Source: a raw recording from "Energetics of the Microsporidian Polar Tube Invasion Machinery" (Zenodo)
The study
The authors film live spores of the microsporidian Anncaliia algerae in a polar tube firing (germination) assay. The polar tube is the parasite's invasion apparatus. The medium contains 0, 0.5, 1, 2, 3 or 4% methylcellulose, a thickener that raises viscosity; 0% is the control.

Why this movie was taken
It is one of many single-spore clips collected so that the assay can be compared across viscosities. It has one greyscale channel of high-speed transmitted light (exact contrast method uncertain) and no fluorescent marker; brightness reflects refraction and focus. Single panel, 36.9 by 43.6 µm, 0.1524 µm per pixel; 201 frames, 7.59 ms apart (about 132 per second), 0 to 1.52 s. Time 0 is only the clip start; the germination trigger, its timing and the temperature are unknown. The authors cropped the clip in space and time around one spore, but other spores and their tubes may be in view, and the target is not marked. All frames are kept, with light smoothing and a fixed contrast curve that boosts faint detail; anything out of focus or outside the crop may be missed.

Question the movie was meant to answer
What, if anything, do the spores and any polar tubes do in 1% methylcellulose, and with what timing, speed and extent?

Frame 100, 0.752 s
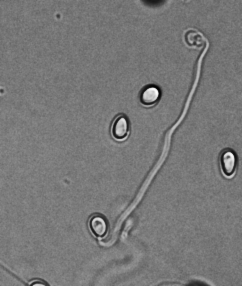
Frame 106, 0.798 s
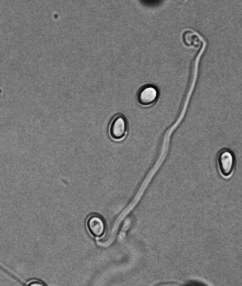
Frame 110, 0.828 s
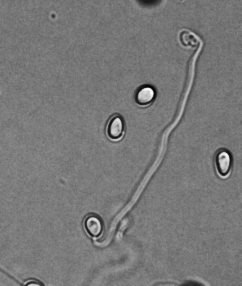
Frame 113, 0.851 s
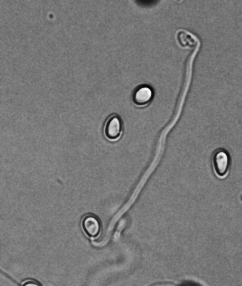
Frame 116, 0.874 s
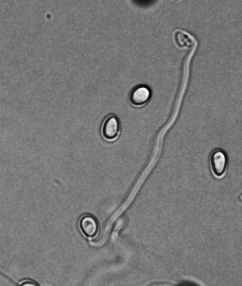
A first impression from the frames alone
The shaft bows most while the whole field drifts, and stops when the drift stops, before cargo is visible. The notes read the outward bow as a filled shaft lengthening between held ends. The contact sheets suggest a confound. The spores drift one way from about 0.74 s to about 1.15 s, and the shaft bows the opposite way, so it lags the drift. Between 1.155 and 1.216 s the unfired spores are still and the bow no longer grows; it may even shrink slightly. That halt comes at or just before the first cargo bead (1.186 s). Drag on an unsupported shaft whose ends are held could therefore cause part of the bow. Against this, the mid-shaft bend already moved the same way before 0.74 s without field drift, and a medium moving rigidly with the chamber would cause no lag. The bow is then weaker evidence of internal pressure than the notes imply.

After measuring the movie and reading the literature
Stage drift probably does not cause the bowing
The fired invasion tube of a microsporidian spore bows sideways, but it moves fastest before the field starts drifting and almost stops as the drift speeds up, so drift is an unlikely main cause, although this one clip cannot exclude a part in the last 1 micrometre.

After a microsporidian spore fires, its polar tube lies as a thin shaft between the spore and a coiled tip until cargo emerges. Here the shaft bows before the cargo appears. The first reader suspected a confound: the field drifts, and a shaft dragged through the medium would bow the other way.

Two checks limit the answer. Medium flow during the drift cannot be measured in this clip, because no speck is in view then. And outward bowing of the same size appears in 0 of 4 drift-free clips, so the reader's own refutation test is not met.

The drift is real and rigid, 5.5 um in all, peaking at 16 um/s. The shaft does move the opposite way, but its timing does not follow drift speed. It moved 3.1 um at up to about 13 um/s before the main drift, nearly stopped as the drift rose to its peak (frames 95-122), then sped up to about 7 um/s while the drift was steady or slowing. 'Bows most while drifting' is therefore wrong for this clip.

The coincidence at the end is partly real. Drift ends at frame 152, the mid-shaft stops at 153-157 and the first bead appears in frame 157. This clip cannot separate drift stop from cargo arrival.

One other clip, Spore 7, has a drift that stops after firing. Specks there moved past the stuck spores at nearly the same velocity before and after the stop, so the medium was carried with the chamber. About half of the mid-shaft's excursion came after the stop, and adding drift to the fit did not help at three mid-shaft stations. A station near the spore showed a small drift term, and some slowing around the stop was seen; both favour drag slightly. The shaft also moved opposite to drift in both drifting clips.

The check turned up a second caution: a speck here was already moving right at about 16 um/s before the stage moved, close to the shaft's early speed. Background flow may help early on, but in Spore 7 the shaft moved against it.

What is seen is the timing; the cause is untested. Filling or pressure is compatible but not shown, and a two-dimensional view could hide tilting. The source paper's searched passages treat tube length only, and earlier work already reports that the tube's wave flattens as cargo emerges. Drift as the main cause is not supported by 2 of 2 drifting clips, a small sample.

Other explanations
1. Drag from drift. For: opposite sign to drift in 2 of 2 drifting clips; similar outward growth in 0 of 4 drift-free clips; stop within 0-6 frames here; lagged r=+0.73; in Spore 7 the s=60 station has k=+0.08+-0.04 and the s=90 station slowed from 4.0 to 2.0 to 1.2 um/s around the drift stop, before rising to 2.2. Against: (c), (d), (e), and the larger motion before drift. About 0.12 as the main cause of the late phase.
2. Background flow independent of the stage. For: a floater here moved right at about 16 um/s in frames 1-11, about 13.5 um/s along the bow direction by my projection, close to peak shaft speed. Against: height unknown, measured only before firing; in Spore 7 the shaft moved against the measured flow; the near-halt at frames 95-122 would need a hold or a change of flow. About 0.3 as a contributor early on.
3. Filling or pressurisation lengthening the shaft. For: traced length rose 27.15 to about 28.0 um over frames 95-157; bow reverses with cargo exit. Against: projected length between fixed stations, not material points; the tip coil was rearranging. About 0.35.
4. Tracing, registration or projection. The view is a 2-D projection and the shaft profile changes with focus, so a tilt out of plane could change apparent bow and length; this is not excluded. A drift-locked registration error is unlikely: references agree to about 0.2 px (0.03 um) against 1.4-3 um. About 0.05 for making the main timing result. The lateral speeds do not depend on averaging; kymographs show them directly.

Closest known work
Nearest: PMC7526891 (opened by passages), Jaroenlak 2020: A. algerae tubes are wavy and 'as infectious cargo emerges from the distal end of the PT, the amplitude of the waveform is reduced'; a static phase follows full extension; 3% shortening. Same: the bow reverses as cargo exits, here and in Spore 7. Left over: mid-shaft sideways motion before cargo and the drift check, a methods point only. PMC10942582 (opened by passages): same dataset, length kinematics. PMC10931468 (opened by passages): tube states and recoil; no lateral motion in the passages returned. PMC10381864, PMC10468886: reviews seen in search only, not opened.

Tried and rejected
First template tracking failed beyond 30 px (fixed window); redone. Spore 7 was first registered on a wrong patch (x and y swapped); its results in checks are discarded and replaced by checks. My earlier use of Spore 11's 1.5 um drift-free excursion as equivalent bowing is withdrawn: relative to its ends that bow shrinks. The out-of-focus second tube stays with the spores to about 0.2 px in its upper part but may be stuck to glass, so it is not used as a flow gauge. Spore 7 stations near the tip (s=185, 215; k=-0.11+-0.09, -0.72+-0.40) are negative or poorly fitted and not relied on. Background flow as sole driver was dropped because Spore 7's shaft moves upstream.

